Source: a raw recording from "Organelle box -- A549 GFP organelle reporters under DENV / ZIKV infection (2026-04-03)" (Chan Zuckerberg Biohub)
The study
Live A549 human lung adenocarcinoma cells, each well carrying one GFP-tagged organelle marker (LAMP1, NCLN, PNPLA2, RPL36, GOLGA2 or MAP1LC3B), were imaged every 6 h on a spinning-disk confocal with dengue virus, with Zika virus, or uninfected (two replicate wells).

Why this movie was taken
It is one of 9 dengue fields with this marker (well C3) in a collection made to follow organelles during infection; it was not chosen for what it shows. Left: GFP-tagged PNPLA2, a marker for lipid droplets, as a maximum projection that may not span the whole cell depth, gamma 0.7, fixed contrast; the brightest parts can saturate. Right: label-free phase, one plane, computed from brightfield. No channel reports which cells are infected. Four frames, at 0, 6, 12 and 18 h after the first; filming began a few hours after virus was added, exact delay and dose not given. 0.352 µm per pixel. Cells can move, divide or detach unseen between frames. Bleaching, drift and focus are uncorrected. Fields of one well may overlap and are not independent replicates; infection effects need comparison with the uninfected wells (A3, B3).

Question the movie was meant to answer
Do the amount and distribution of PNPLA2-GFP signal, and the cells' number and appearance in phase, change over 18 h in a dengue-exposed well, and if so, how?

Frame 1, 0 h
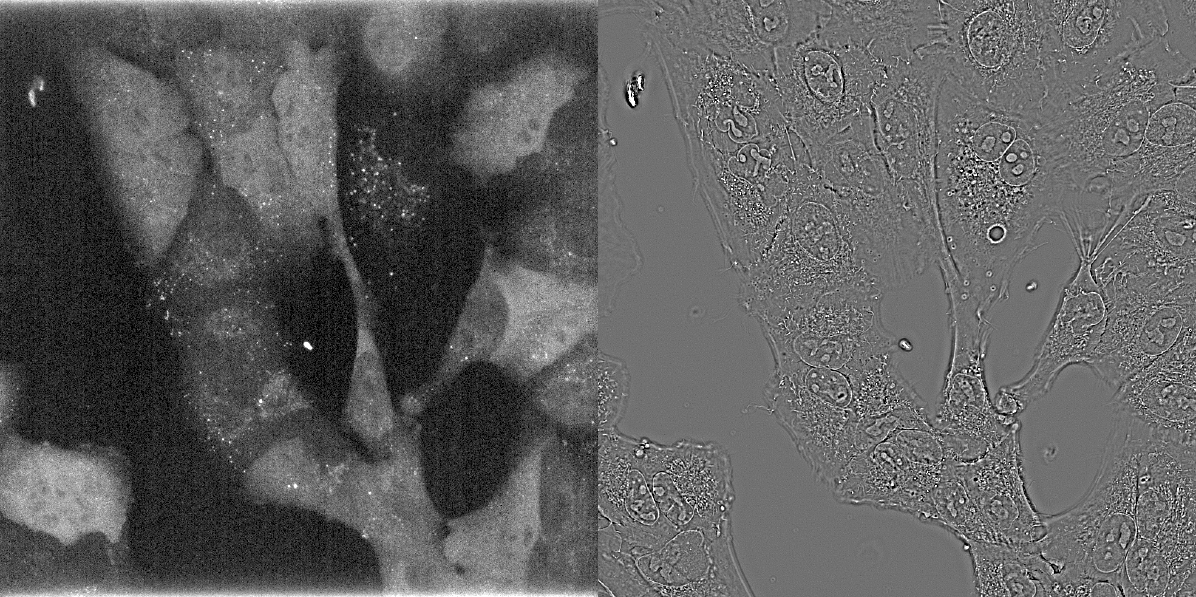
A549 cells, a lung epithelial cancer line, store surplus fatty acids as triglyceride in lipid droplets. PNPLA2 (ATGL) sits on the droplet surface and makes the first cut in that triglyceride, releasing fatty acids for mitochondrial oxidation and membrane synthesis. In other work, dengue replicates on remodelled ER membranes, its capsid protein binds droplets, and infection can drive autophagic consumption of droplet lipid. The experiment therefore asks whether the PNPLA2 pool or its droplets shift as infection proceeds, though nothing here identifies infected cells.

At this point the cells look healthy: they are flat and adherent in patches with open gaps, with clear nuclear outlines and nucleoli, and there is no widespread rounding or blebbing. One slender cell stretches a long process along the gap. Most cells hold PNPLA2-GFP as a diffuse pool with scattered puncta, probably droplets. The haze extends over nuclei, so much of the tagged protein is apparently not droplet-bound. Haze brightness differs severalfold between neighbours, probably reflecting expression level and cell thickness. A broad, apparently binucleate cell has almost no haze but dozens of puncta, which coincide with coarse granules beside its nuclei in phase; its limited PNPLA2 may be largely droplet-bound. With virus already added hours ago, this is not a pre-infection baseline.

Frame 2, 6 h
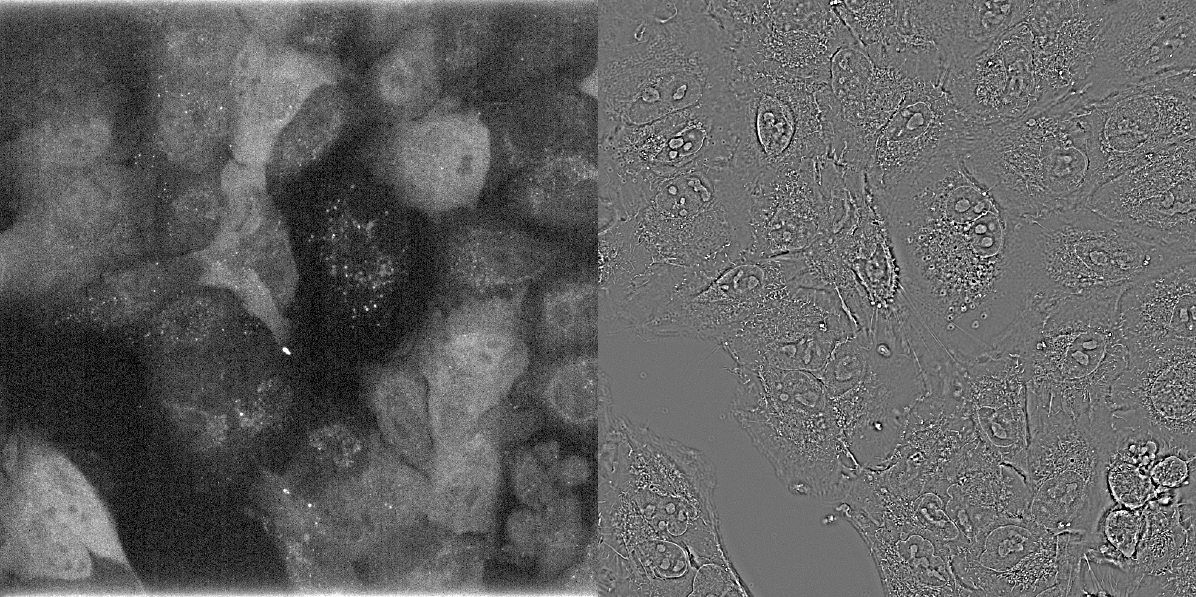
The A549 cells stay motile and close the gaps between patches. Bare ground falls from about 22% to 7% of the field, because the edges that faced each other across the smaller openings now mostly meet, leaving one main opening. The slender cell no longer spans its gap and cannot be followed with confidence. Spreading, migration and unseen divisions could all contribute, so tighter packing alone does not measure proliferation.

The binucleate cell has shifted but still has little haze and dozens of PNPLA2-GFP puncta, matching its granules in phase. Its punctate pool has therefore persisted for 6 h, although individual droplets could have turned over. Elsewhere cells keep their mix of haze and puncta. Haze per covered area is unchanged, but bright puncta per cell area drop by about a third. Uninfected fields also lose bright puncta over this interval, so crowding, time in culture, bleaching or focus are likelier reasons than dengue.

Beside a flat cell near the field's margin, a cluster of rounded bodies has appeared: two about 15 µm across, a smaller one, and many small blebs, all with modest GFP. Blebbing and death fit this lobed form better than metaphase rounding, but a blebbing late division is possible and dengue cannot be assigned as the cause. Most other cells remain flat.

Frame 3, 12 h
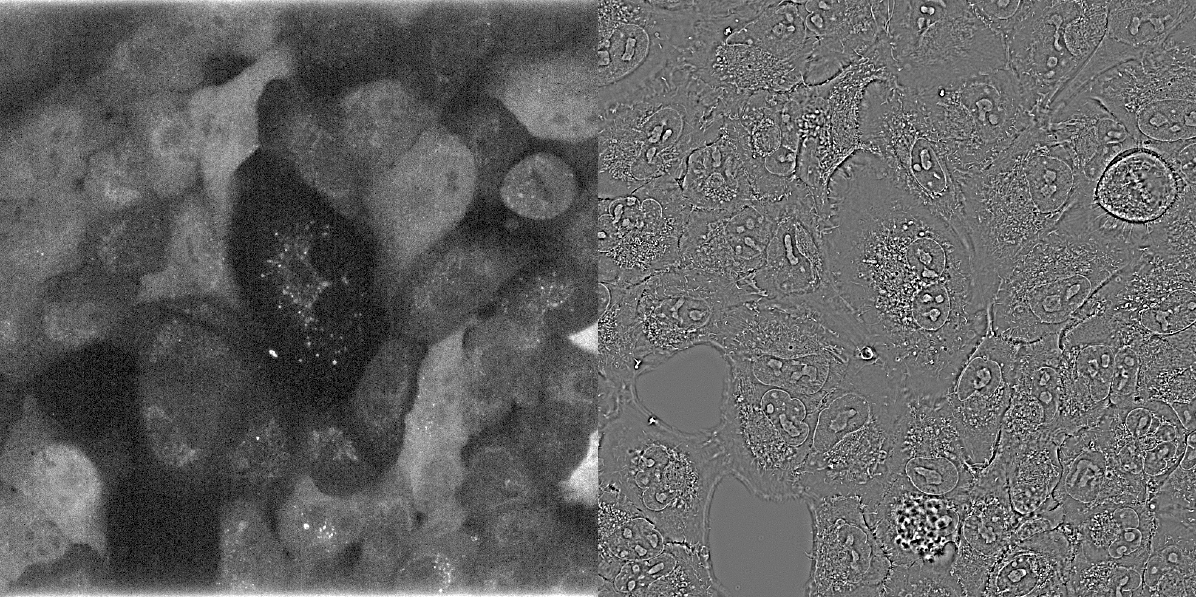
The A549 cells keep filling free space: the main opening has shrunk to two smooth-edged holes, together about 4% of the field, and the layer is nearly confluent. At least one cell is apparently dividing. It has rounded up to about 28 µm, with a mottled central bar in phase matched by a strip lacking PNPLA2-GFP, probably a metaphase plate. Its puncta persist, so droplets are apparently carried into mitosis. Several flat cells now show lobed or multiple nuclei, which also occur in the uninfected wells and so are no sign of dengue by themselves.

The binucleate cell still has little haze, and its puncta lie mainly beside its nuclei, with a few farther out. The very bright spot near its edge is probably debris: it matches a refractile body and already lay in a bare gap at 0 h. Bright puncta across the field have thinned a little more while haze per covered area holds steady, as in uninfected fields, so this is not a specific PNPLA2 response to virus.

The bubble-like cluster is gone and flat cells occupy its place; detachment or respreading could explain this. A new coarsely granular round body, about 23 µm across, coincides with a hazy PNPLA2-GFP cell holding a few very bright puncta. It may be a dying cell, a corpse on a living neighbour, or a living cell packed with granules. No widespread death is visible.

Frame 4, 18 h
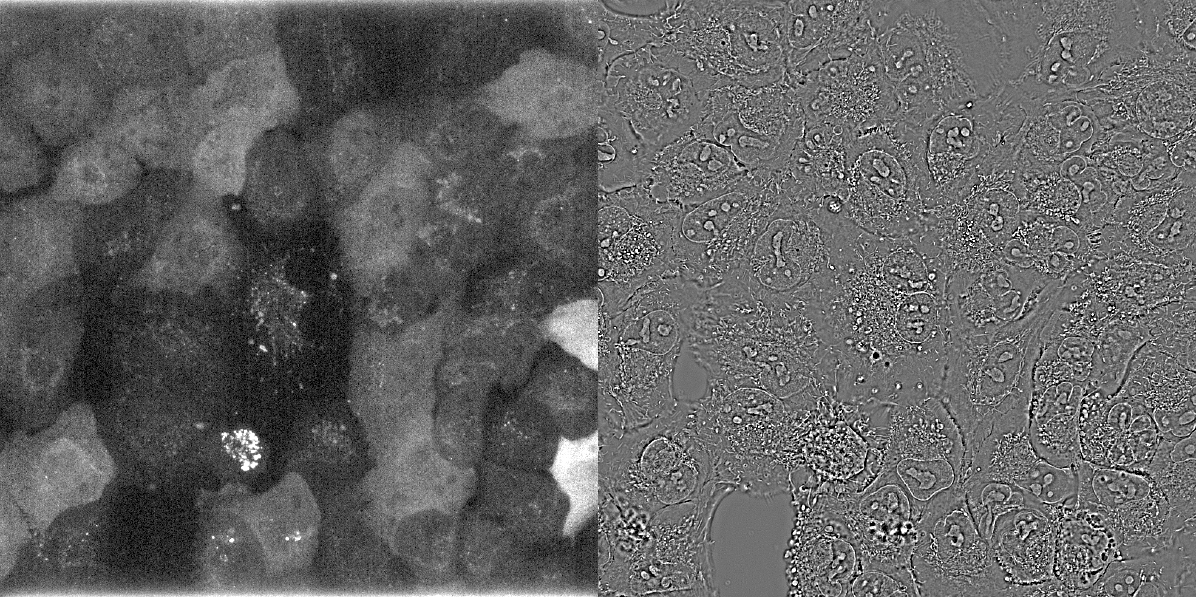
The A549 layer continues to close: one of its two remaining holes is now a sliver, and the other has narrowed, leaving about 2% bare. The mitotic cell is gone and flat cells occupy its site, consistent with completed division, although I cannot identify its daughters with confidence.

One site near the larger hole has gained a cluster of intense PNPLA2-GFP puncta about 14 µm across, within a larger coarse granular mass in phase. This could be a droplet-loaded cell or a collapsing one with concentrated or autofluorescent contents; saturation prevents measuring its signal. The hazy cell that coincided with the round body at 12 h, or one very like it, now lies about 12 µm away, flat and nucleated, with a smaller patch of dark granules carrying bright puncta. Respreading or engulfment of a corpse fits better than simple death. Several other cells have gained coarse dark granules or bead-like vacuoles at their margins, a local change that could be stress.

The binucleate cell keeps its low haze and juxtanuclear puncta, some now in short rows, perhaps along cytoskeletal tracks. In some neighbours, PNPLA2-GFP patches border a rounded zone cupped by a lobed nucleus; lobed nuclei also occur in uninfected wells. Over 18 h, packing increased without widespread death. Haze per covered area held steady and bright puncta ended sparser than at the start, as in uninfected fields, so no PNPLA2 change here can be assigned to dengue without infection labels.

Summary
A549 cells store triglyceride in lipid droplets, and PNPLA2 (ATGL) starts its release from the droplet surface. At 0 h, the cells are flat, motile patches separated by open gaps. Most carry diffuse PNPLA2-GFP plus scattered puncta, at levels differing severalfold between neighbours. By 6 h, the central gaps have largely closed, and a blebbed cluster suggests a dying cell, although flat cells occupy its place by 12 h. At 12 h, the layer is nearly confluent, one cell has rounded up with a probable metaphase plate, and a coarsely granular round body coincides with a hazy cell. By 18 h, the last openings have narrowed, the mitotic cell is gone, one site holds an intense punctate cluster, and several cells have coarse granules or marginal vacuoles. A binucleate cell with little haze keeps its juxtanuclear puncta throughout. Spreading, migration and division probably all contribute to the packing. In other work, dengue-induced autophagy depletes droplet triglyceride [PMC3185800]; that process cannot be identified here.

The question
Partly. Cells cover the bare ground (about 22, 7, 4 and 2% bare at 0, 6, 12 and 18 h), and a rough count of nuclear outlines rises from about 30 to about 50; migration into the field contributes. Most cells stay flat, with local, ambiguous signs of stress or death (6, 12 and 18 h). PNPLA2-GFP haze per covered area is steady. Bright puncta per cell area fall by about half to 12 h and partly recover at 18 h, helped by the intense cluster. Three uninfected fields from wells A3 and B3 also close their gaps and lose a third to a half of their puncta by 12 h, so neither trend points to dengue; bleaching and focus may contribute. Coarsely granular or vacuolated cells also appear in two other dengue fields, and look rarer in the three uninfected ones. That difference is untested and the dengue fields share one well. Whether dengue caused any change remains unanswered without infection labels.

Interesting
1. The binucleate cell has bright puncta but almost no haze in all four frames, forming short rows by 18 h. Its PNPLA2 may be mostly droplet-bound. Alternatively, it may barely express the tag, with autofluorescent lysosomes supplying the puncta. Persistence is fairly certain; identity is not. A neutral-lipid dye, LysoTracker and untagged cells would distinguish these.

2. The haze covers nuclei, and in some bright cells dark spots within it match nucleoli in phase. This suggests nucleoplasmic PNPLA2-GFP or a freed GFP fragment. Related GFP-tagged lipases can keep a cytoplasmic pool besides the droplet pool [PMC3669214], but that does not explain nuclear signal. Confidence is moderate, because projection adds overlying cytoplasm. Confocal z-stacks with a nuclear dye, plus an anti-GFP blot, would test it.

3. The granular round body at 12 h coincides with a hazy cell holding very bright puncta; at 18 h a similar flat, nucleated cell about 12 µm away carries fewer dark granules with bright puncta on them. It may have engulfed a corpse, or a granular cell may have respread. This is speculative; imaging every few minutes with a death dye and a dengue antigen stain at the end would help.

